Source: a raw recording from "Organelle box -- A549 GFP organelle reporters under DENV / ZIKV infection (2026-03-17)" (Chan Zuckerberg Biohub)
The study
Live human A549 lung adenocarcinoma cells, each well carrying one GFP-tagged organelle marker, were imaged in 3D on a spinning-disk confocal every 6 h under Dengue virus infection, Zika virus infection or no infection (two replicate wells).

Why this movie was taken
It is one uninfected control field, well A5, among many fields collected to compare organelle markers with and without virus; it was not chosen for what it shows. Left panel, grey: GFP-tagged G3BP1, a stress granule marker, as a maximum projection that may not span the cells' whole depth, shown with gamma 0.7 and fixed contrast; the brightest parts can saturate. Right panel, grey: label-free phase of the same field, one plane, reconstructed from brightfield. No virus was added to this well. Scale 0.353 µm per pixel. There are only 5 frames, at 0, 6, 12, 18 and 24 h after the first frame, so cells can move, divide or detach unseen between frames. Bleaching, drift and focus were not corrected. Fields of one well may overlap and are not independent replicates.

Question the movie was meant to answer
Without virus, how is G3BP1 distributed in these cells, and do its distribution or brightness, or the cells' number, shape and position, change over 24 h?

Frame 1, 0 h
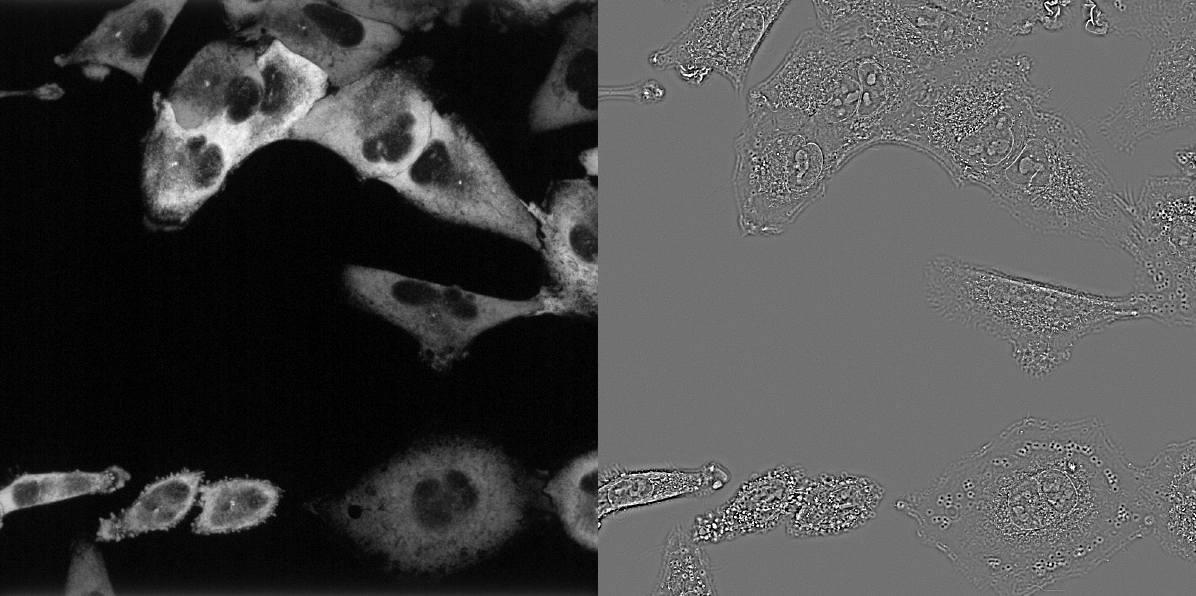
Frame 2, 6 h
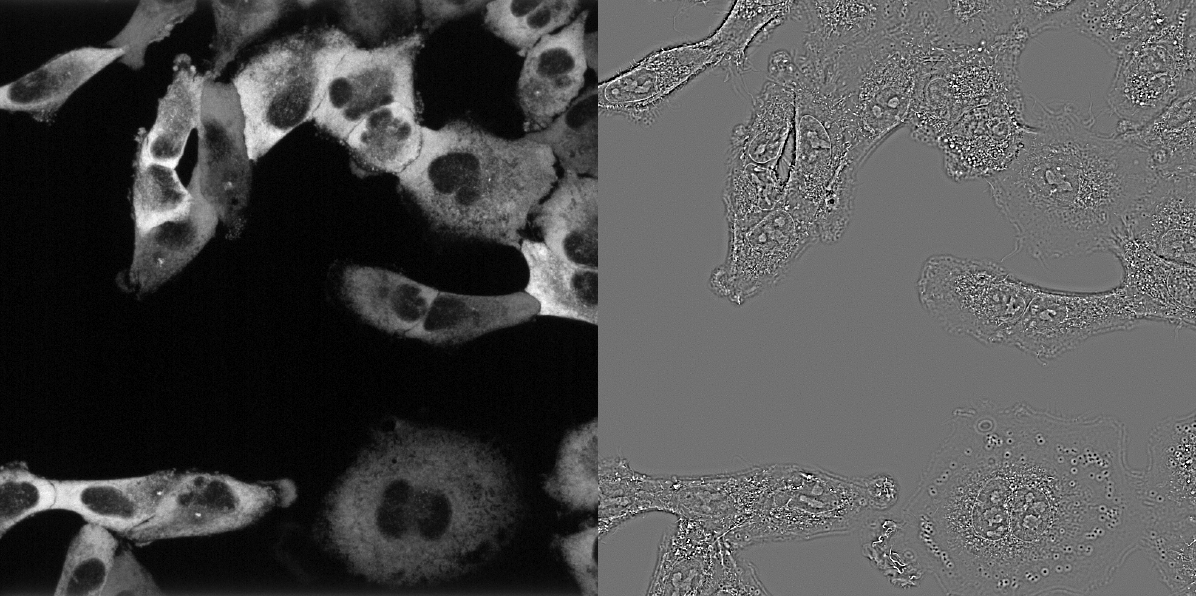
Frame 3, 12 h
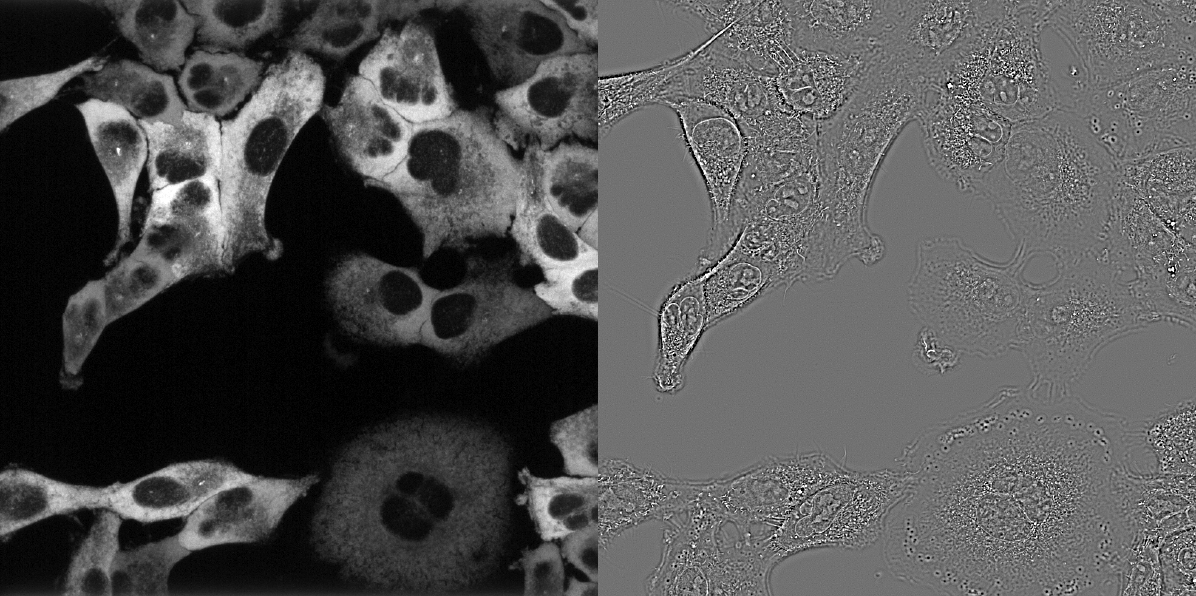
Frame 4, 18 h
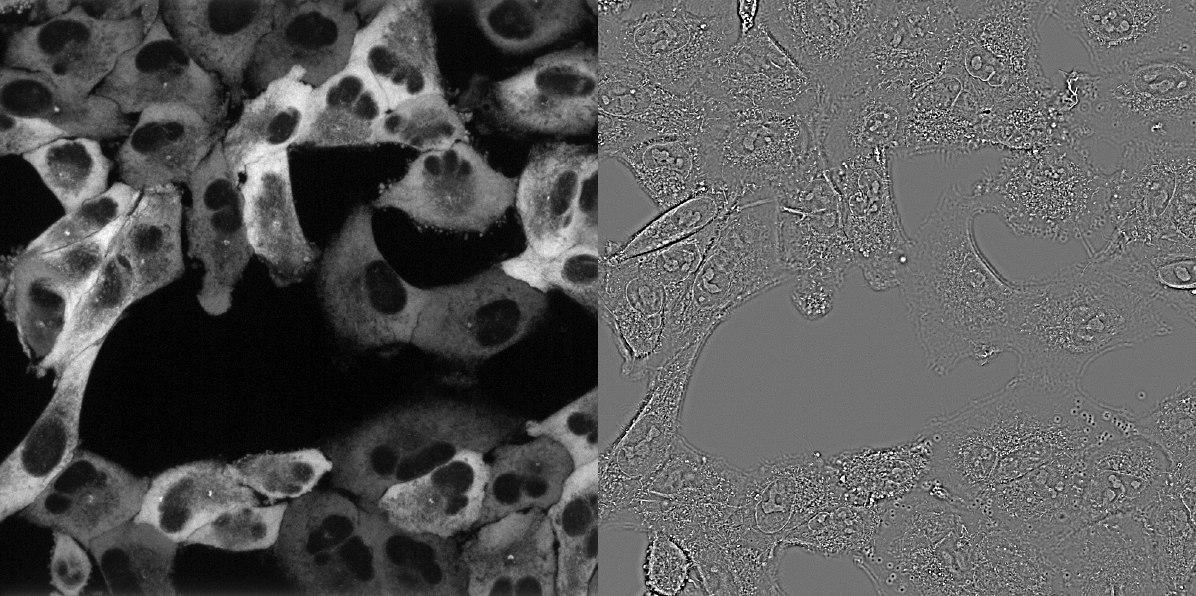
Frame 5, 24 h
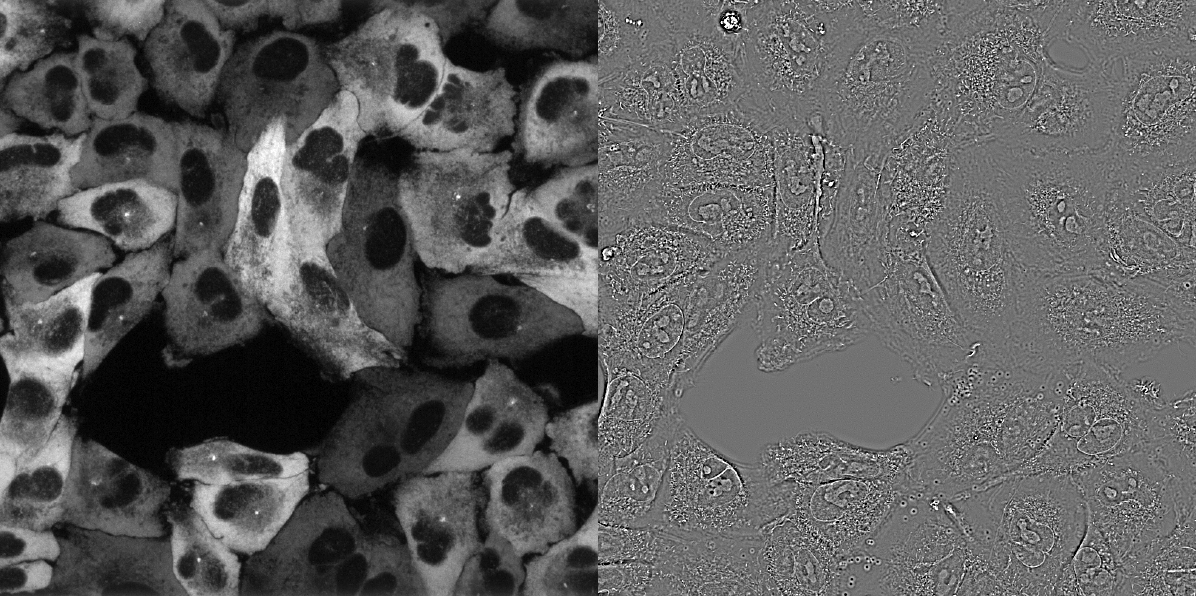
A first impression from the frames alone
About one persistent G3BP1 spot per cell, in the G3BP1-poor perinuclear zone. Frames: many cells carry one, sometimes two, compact bright spots close to the nucleus. The spots often lie where surrounding G3BP1 is low, and their number per cell does not build up as cells spread and crowd. Known: stress granules usually form as many scattered cytoplasmic bodies and come and go, so low copy number and a fixed juxtanuclear site are not typical. Inference: the spot may be a centrosome-associated pool of G3BP1, perhaps with local mRNA or translation factors, or an aggresome-like deposit of tagged protein. This matters for the virus comparison, because automated counting could score a normal spot as a stress granule.

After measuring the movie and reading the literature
One small G3BP1 dot beside many nuclei
In four uninfected fields of lung cancer cells, about half the cells (196 of 378 counts) showed a tiny bright dot of a stress-granule protein near the nucleus, nearly always a single one; what the dot is remains untested.

Tests first. Naming this spot needs a centrosome marker, antibody to endogenous G3BP1 and an untagged or free-GFP control. None can be run here. The one internal test went against a core centrosomal component: 0 of 2 metaphase-like cells show a spot at both poles.

What is seen. In the main movie the detector finds 8, 8, 14, 21 and 31 strong bright peaks over five frames, against 0, 0, 0, 1 and 3 dark ones. Maximum projection skews noise towards bright, so this control is good but not perfect. Over four uninfected fields, 196 of 378 nuclear groups have a spot within 15 um and 179 of those 196 have exactly one; 182 have none (sums of). Cells recur across frames, so these are not 378 independent cells. The reader's 'about one' holds for positive cells; 'most cells' holds at 24 h in the main movie (19 of 27) but not overall. 'Persistent' is untested for individual spots. The population contrast neither climbs nor fades steadily (1.72, 1.41, 1.56, 1.63, 1.77).

Position. Spots lie nearer nuclei than random cytoplasm (pooled median 4.9 vs 6.6 um), and their surroundings are G3BP1-poor (ring ratio 0.79 vs 1.02; 84% vs 45% below 1). The random points were not distance-matched, so part of this may be nearness to the nucleus. Distances are in projection, which may miss part of the cell.

Controls. All 3 other uninfected movies repeat it, two from another well. Virus-well cells show what many granules look like: 199 peaks in ZIKV frame 5. The basal spot differs in number.

Explanation, untested. A single body in nuclear notches is where an interphase centrosome is expected; I give a pericentrosomal pool about 45%. Against it: no detectable spot in 48% of groups, the mitotic result, and no extra phase granularity at the spots (SD 37.0 vs 39.2). A tagged-protein deposit or P-body-like granule would sit in the same place. Lysosomal autofluorescence is not excluded: spot excess rises with G3BP1 level (rho 0.45), but in an unthresholded test the dark control rose more (0.57 vs 0.44).

Print. No paper comes with the record. The nearest paper opened, PMC8595238, reports RNA-binding proteins and translation factors at centrosomes; the passages read do not name G3BP1. The satellite proteome text has no match for G3BP. What is left as new is the spot itself, in this tagged line, with its identity open.

Use. In these four fields, automated granule counting would meet about one spot in half the cells without virus, so a threshold of one granule per cell would miscall them.

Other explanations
1) Small aggregate or aggresome-like deposit of tagged protein, or a P-body-like basal granule near the cytocentre, about 27%. For: would sit at the same site (established knowledge); irregular, multi-speck shapes. Against: no steady growth of contrast, which does not exclude it.
2) Lysosome- or Golgi-associated G3BP1, or autofluorescence, about 17%. For: same perinuclear zone; rods and specks. Against: usually one compact site; spot excess rises with local G3BP1 (rho 0.45). But that test is biased by the contrast threshold; without a threshold the strongest bright peak gave rho 0.44 and the dark-peak control gave more, 0.57. Autofluorescence is not excluded.
3) Canonical stress granules, about 6%. Against: one spot rather than many. The same detector finds 199 peaks over 36 nuclear groups in ZIKV frame 5. An isolated uninfected cell with scattered granules also exists (other3 frame 3).
4) Noise, projection or display effect, about 5%. A maximum projection selects bright pixels, so it skews noise upwards and the dark-peak control is not perfectly fair; gamma was inverted before measuring; saturation in main was at most 0.05%. Against: one site per positive cell, repeated in four fields.

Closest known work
Nearest opened: PMC8595238 (opened in parts), review of mRNA at centrosomes. Same: RNA-binding proteins, ribosomes and initiation factors occur at centrosomes. Differs: the passages read do not name G3BP1. Left as new: only a single small G3BP1-GFP spot in about half of unstressed A549 nuclear groups; its centrosomal identity is unproven.
PMC6627235 (opened by keyword): centriolar satellite proteome; no match for G3BP, CAPRIN, stress granule or P-bodies in the text; supplementary tables not seen.
Abstract openings only, not opened: PMC7921557, exon junction complexes at basal bodies, a different protein in quiescent cells. PMC3216988, stress granules coalescing near the nucleus under an arsenical drug. PMC6826007, GFP-G3BP1 zebrafish reporter, heat response. PMC6613768, ZIKV alters stress-granule protein distribution.
Image databases of tagged or antibody-stained proteins were not reachable, so a basal spot may be visible there.

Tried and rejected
Relative-contrast detector without a noise model: bright and dark peaks too similar at low thresholds. First noise-model script returned no output. Autofluorescence test by cell brightness: inconclusive, dark control rose more. Phase at the spots: mean 113.8 vs 113.6, SD 37.0 vs 39.2, no distinct object. One mitotic crop was mis-aimed. Other rounded cells: three smooth ones without a spot (other3 frame 5 and two in DENV frame 5), two with an off-centre bright speck or clump (other2 frame 3, other3 frame 3); stage unknown, so not used as a mitotic test. Spot loss in infected wells: by eye many granule-free DENV cells at 24 h lack a clear spot, but the automated count found a spot in 12 of 24 groups, granules included; not claimed.

